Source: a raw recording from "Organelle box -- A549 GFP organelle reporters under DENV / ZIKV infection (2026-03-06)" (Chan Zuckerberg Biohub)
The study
Live human lung adenocarcinoma A549 cells, each well carrying one of six GFP-tagged organelle markers, were imaged in 3D every 6 h on a spinning-disk confocal in two uninfected wells, a Dengue-virus well and a Zika-virus well. For this marker there are 17 uninfected, 9 Dengue and 8 Zika fields.

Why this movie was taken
It is one uninfected control field (well A6), for comparison with infected fields shown at the same fixed contrast. Left: GFP-tagged PEX3, a peroxisome marker, as the archive's maximum projection, which may not span the cells' whole depth (gamma 0.7; the brightest parts can saturate). Right: label-free phase, one plane, reconstructed from brightfield. Scale 0.353 µm per pixel. Only 4 frames, at 0, 6, 12 and 18 h after the first; filming began a few hours after virus was added to the infected wells. Cells can move, divide or detach unseen between frames, so following single cells is uncertain. No correction for bleaching, drift or focus was added. Fields of one well may overlap and are not independent replicates. The field was not chosen for what it shows and may be uneventful.

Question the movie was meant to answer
Without virus, do the amount, brightness and distribution of the PEX3 signal, and the number, shape and arrangement of the cells, change or stay the same over 18 h?

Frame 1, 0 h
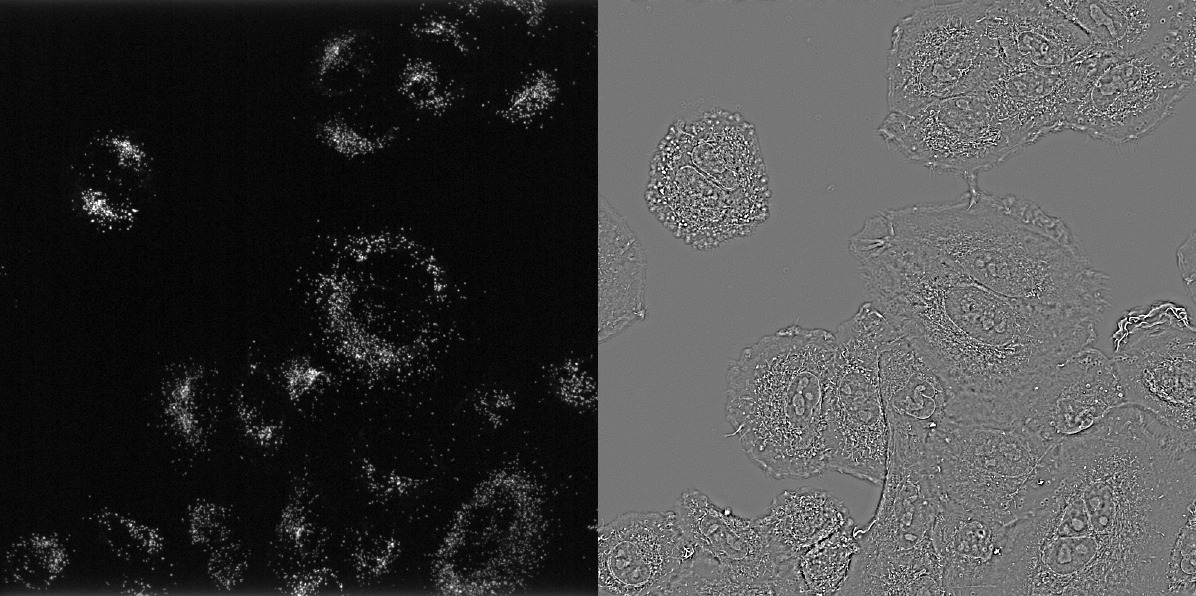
These A549 lung carcinoma cells carry GFP on PEX3, a peroxisomal membrane protein that docks PEX19 and its cargo so that new membrane proteins can be inserted. Each punctum is therefore probably one peroxisome or a tight cluster. From other work, peroxisomes oxidise very long-chain fatty acids, make ether lipids, handle hydrogen peroxide and host the antiviral adaptor MAVS. Flavivirus capsids bind PEX19 and lower peroxisome number, although in A549 cells the Zika capsid does so even when it cannot bind PEX19 (PMC8874546). This uninfected field tests how much the population drifts without virus.

At the start the cells look mostly healthy and subconfluent: flat, spread islands with distinct nuclei and nucleoli, covering about 70% of the field, with a thin cytoplasmic bridge joining the upper island to a large cell. Their peroxisomes are mainly discrete puncta, crowded around nuclei as caps or crescents and sparse toward the edges, as expected if microtubules position them. In the large central cell they surround two nuclei, and another ring surrounds three nuclei pressed together at the lower right, suggesting multinucleate cells, although overlapping neighbours could look similar. The isolated, compact, granular body holds two nuclei against an internal line with a peroxisome group on the outer side of each, possibly a recently divided pair; its knobbly margin could instead mean stress. PEX3 brightness varies between cells, perhaps through expression or cell thickness.

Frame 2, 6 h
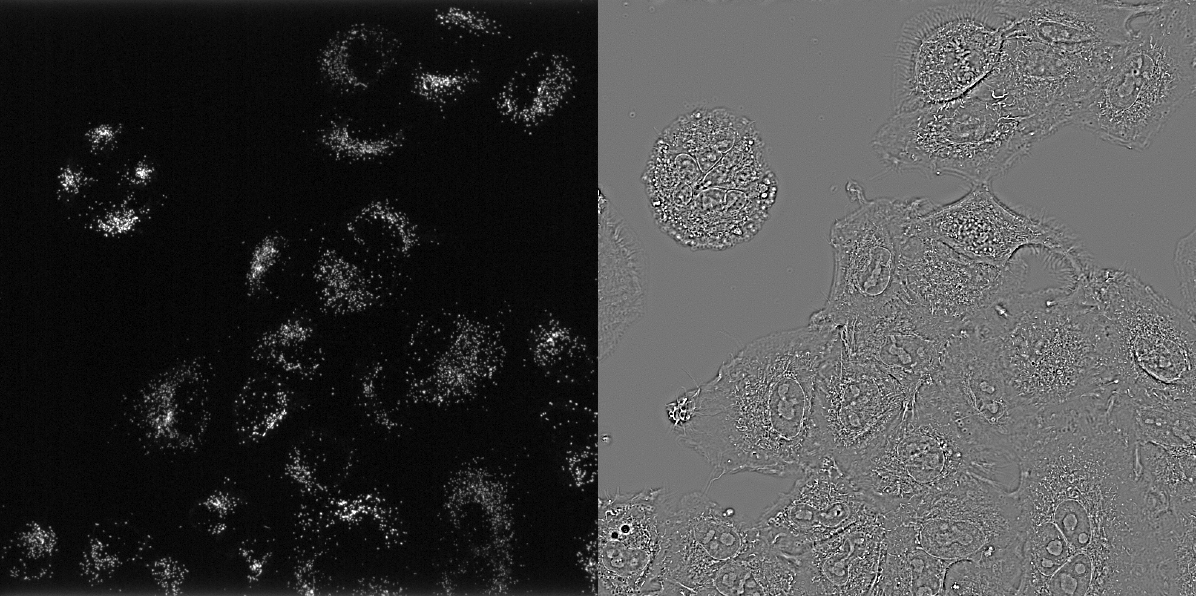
The peroxisome population persists while the cells divide and rearrange around it. In the isolated compact colony, two PEX3 groups have become four, separated by new internal boundaries within almost the same outline (about 1,800 to 2,000 µm²). This supports the divided-pair reading over stress: both cells probably divided, sharing their peroxisomes among daughters that stay tightly attached instead of spreading. The colony's PEX3 signal rose by only about a quarter while its cells doubled, so each daughter starts with fewer peroxisomes than its parent had.

The large central ring is gone, replaced by several smaller cells with their own peroxisome caps or patches. The big cell may have divided or migrated; the broad PEX3 patch in a granular cell further into the sheet could be it, so this is not evidence of peroxisome loss. The lower-right cell keeps its three nuclei and surrounding peroxisomes, strengthening the multinucleate interpretation.

Neighbours spread into open substrate, while two cells have drawn in and become granular: one in the upper island, with fine radial retraction fibres, and one at the tip of the central group, beside a fibre-fringed concave margin. Mitosis could explain either, but neither is fully rounded, so simple retraction fits too. PEX3 remains punctate and perinuclear, without general dimming.

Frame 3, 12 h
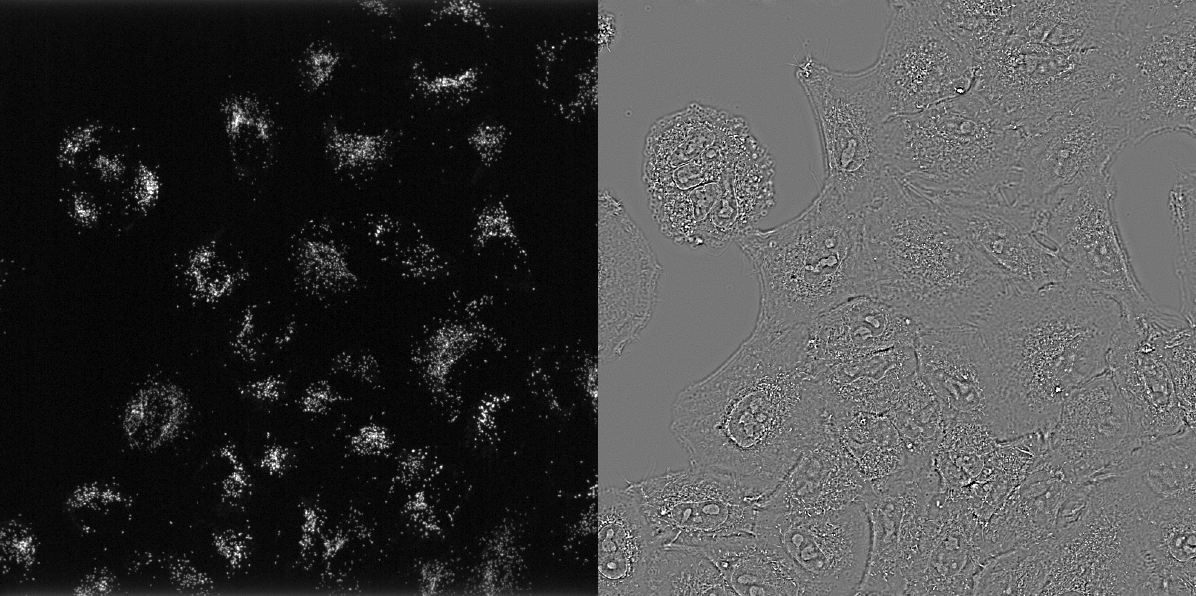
The cells are closing into a more continuous sheet while their peroxisomes stay punctate and mostly perinuclear; cells now cover about 86% of the field, up from 75% at 6 h. The upper island and central cells, joined by a narrow waist at 6 h, now share a broad contact zone, and no drawn-in cell remains in either, so those retractions were probably temporary. The remaining free margins bow inward between anchored tips, as expected of contractile actin arcs, and one tip reaches the compact colony. That colony keeps its outline and four PEX3 groups, so it shows no further division, although its peroxisomes have shifted around the nuclei and one group now lies between them rather than on the outer side.

In the lower centre, more numerous, compact PEX3 clusters accompany smaller, tightly packed cells. Division probably contributed, with daughters sharing the peroxisomes, but crowding and migration could also do this. The large granular cell's broad patch has become a crescent along one side of its nucleus, and the leading cell at the lower-left margin now has peroxisomes around its nucleus: redistribution rather than loss. The lower-right nuclear cluster is out of view, but loose PEX3 puncta remain along the nearby lower edge, so that cell may have slid partly out of the field. Individual puncta show no general dimming.

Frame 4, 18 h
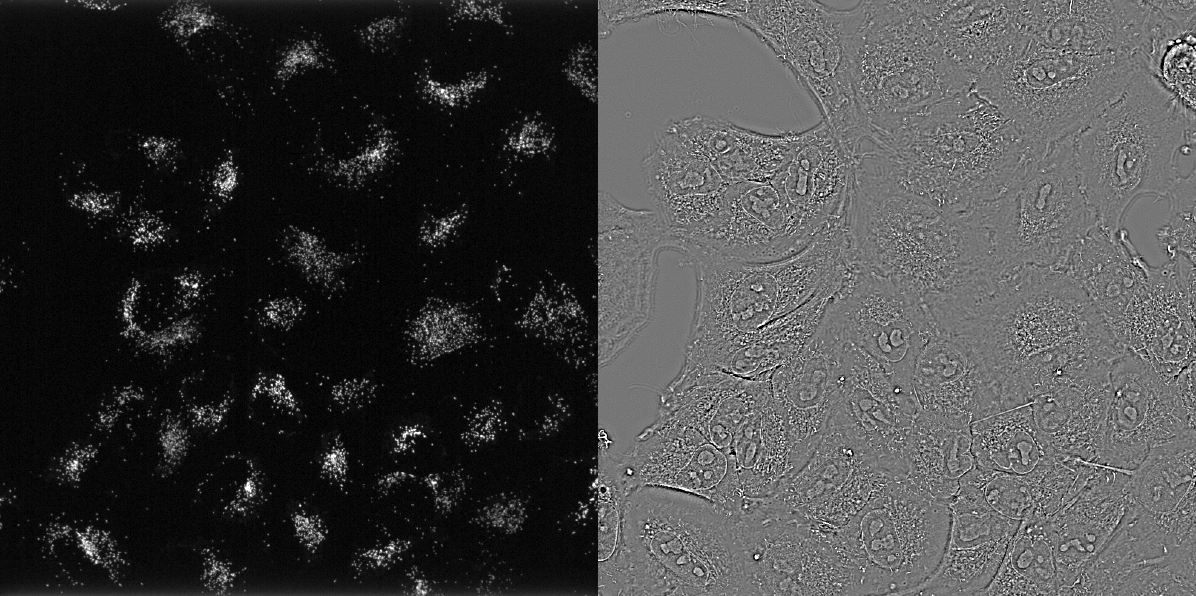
The compact colony has opened out and joined the sheet. Its four cells have flattened and lie about 15 µm closer to their neighbours, with clear nuclei, a smooth inward-curving upper edge and a broad contact with the sheet. Each PEX3 group lies beside its own nucleus, so the colony was four viable cells, and its earlier knobbly outline was not lasting stress. Probably, new adhesions and actin-driven spreading overcame the tight cell-cell cohesion; the shift suggests that the cells also crawled toward the sheet or were pulled by it.

Elsewhere the sheet keeps closing: the right-hand gap has narrowed, and cells along the top now border the upper opening. At the lower-left margin, smaller cells with separate PEX3 patches occupy the place of the single peroxisome ring. Division could produce this, but a similar ring around one nucleus now lies some 35 µm further up the margin, so the leading cell may simply have moved. The large granular cell's crescent has become a broad patch again, probably as its nucleus and peroxisomes shifted relative to each other. One rounded cell at the upper right may be mitotic or dying.

Across 18 h without virus, visible nuclei rose from about 26 to 40 and coverage from about 70% to 94%. Total PEX3 signal rose by roughly 30-45%, staying close to proportional to nuclei, and typical puncta did not dim.

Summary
PEX3 helps insert proteins into the peroxisomal membrane, so the GFP puncta mark a population of peroxisomes. In these uninfected A549 cells the population stayed punctate and mostly perinuclear while the sheet around it was rebuilt. At 0 h the cells formed separate islands with open substrate between them. By 6 h the compact colony had gone from two PEX3 groups to four, with new cell boundaries, so both cells probably divided and shared out their peroxisomes. The large central ring had been replaced by smaller PEX3 groups, and two cells had drawn in. By 12 h those areas were flat again, the islands had merged, and their inward-curving free edges suggested actomyosin tension. By 18 h the compact colony had flattened against its neighbours, and smaller cells lined the lower-left margin. Elsewhere, a granular cell's peroxisomes apparently changed from a patch (6 h) to a crescent (12 h) and back (18 h). Microtubule transport, which moves peroxisomes in mammalian cells (PMC5888202), may drive such shifts, as may movement of the nucleus, although neither microtubules nor the motion itself was seen.

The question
Largely answered for this field. Cell number and packing increased: visible nuclei rose from about 26 to 40 (hand counts) and cell coverage from about 70% to 94%, through division, entry from outside the field, or both. Cell shape and arrangement changed, from separate islands (0 h) through merging (12 h) to a more continuous sheet (18 h). PEX3 remained punctate and mainly perinuclear. Its total signal rose by about 30-45%, depending on how it is measured, so signal per nucleus stayed level or fell by up to about 15%; the typical punctum kept its brightness to within about 10%. Three other uninfected fields, from this well and a second one, behaved alike: coverage rose to 90-97%, punctate PEX3 signal by about 25-50%, and punctum brightness stayed within about 7%. Rising density is therefore part of the control behaviour, and infected fields should be compared per cell at matched density. Flattening, projection depth and saturation still limit the brightness values, and the nuclear counts are approximate.

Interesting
1. The compact colony's peroxisomes lie largely on the outer sides of its cells, away from the central contacts, at 0, 6 and 18 h, but at 12 h one group lies between the nuclei. Daughters may inherit this polarity from centrosomes left at the spindle poles, yet it is not fixed. Moderately sure of the pattern, unsure of the cause; label centrosomes and microtubules and film every few minutes.

2. That colony stayed compact for at least 12 h, was touched by a neighbour's tip at 12 h, and by 18 h had spread and shifted about 15 µm toward the sheet. Contact may have triggered spreading or pulled the colony in, but delayed adhesion or chance timing fits too. Low confidence; compare colonies with and without contact, imaging E-cadherin and focal adhesions.

3. The lower-right cell seems to enclose three nuclei within one peroxisome ring at 0 and 6 h. Failed cytokinesis or fusion could produce this, with peroxisomes scaling to the larger cytoplasm. Moderate confidence, because overlapping cells could mimic it; label membrane and DNA, then count peroxisomes per nucleus in 3D.

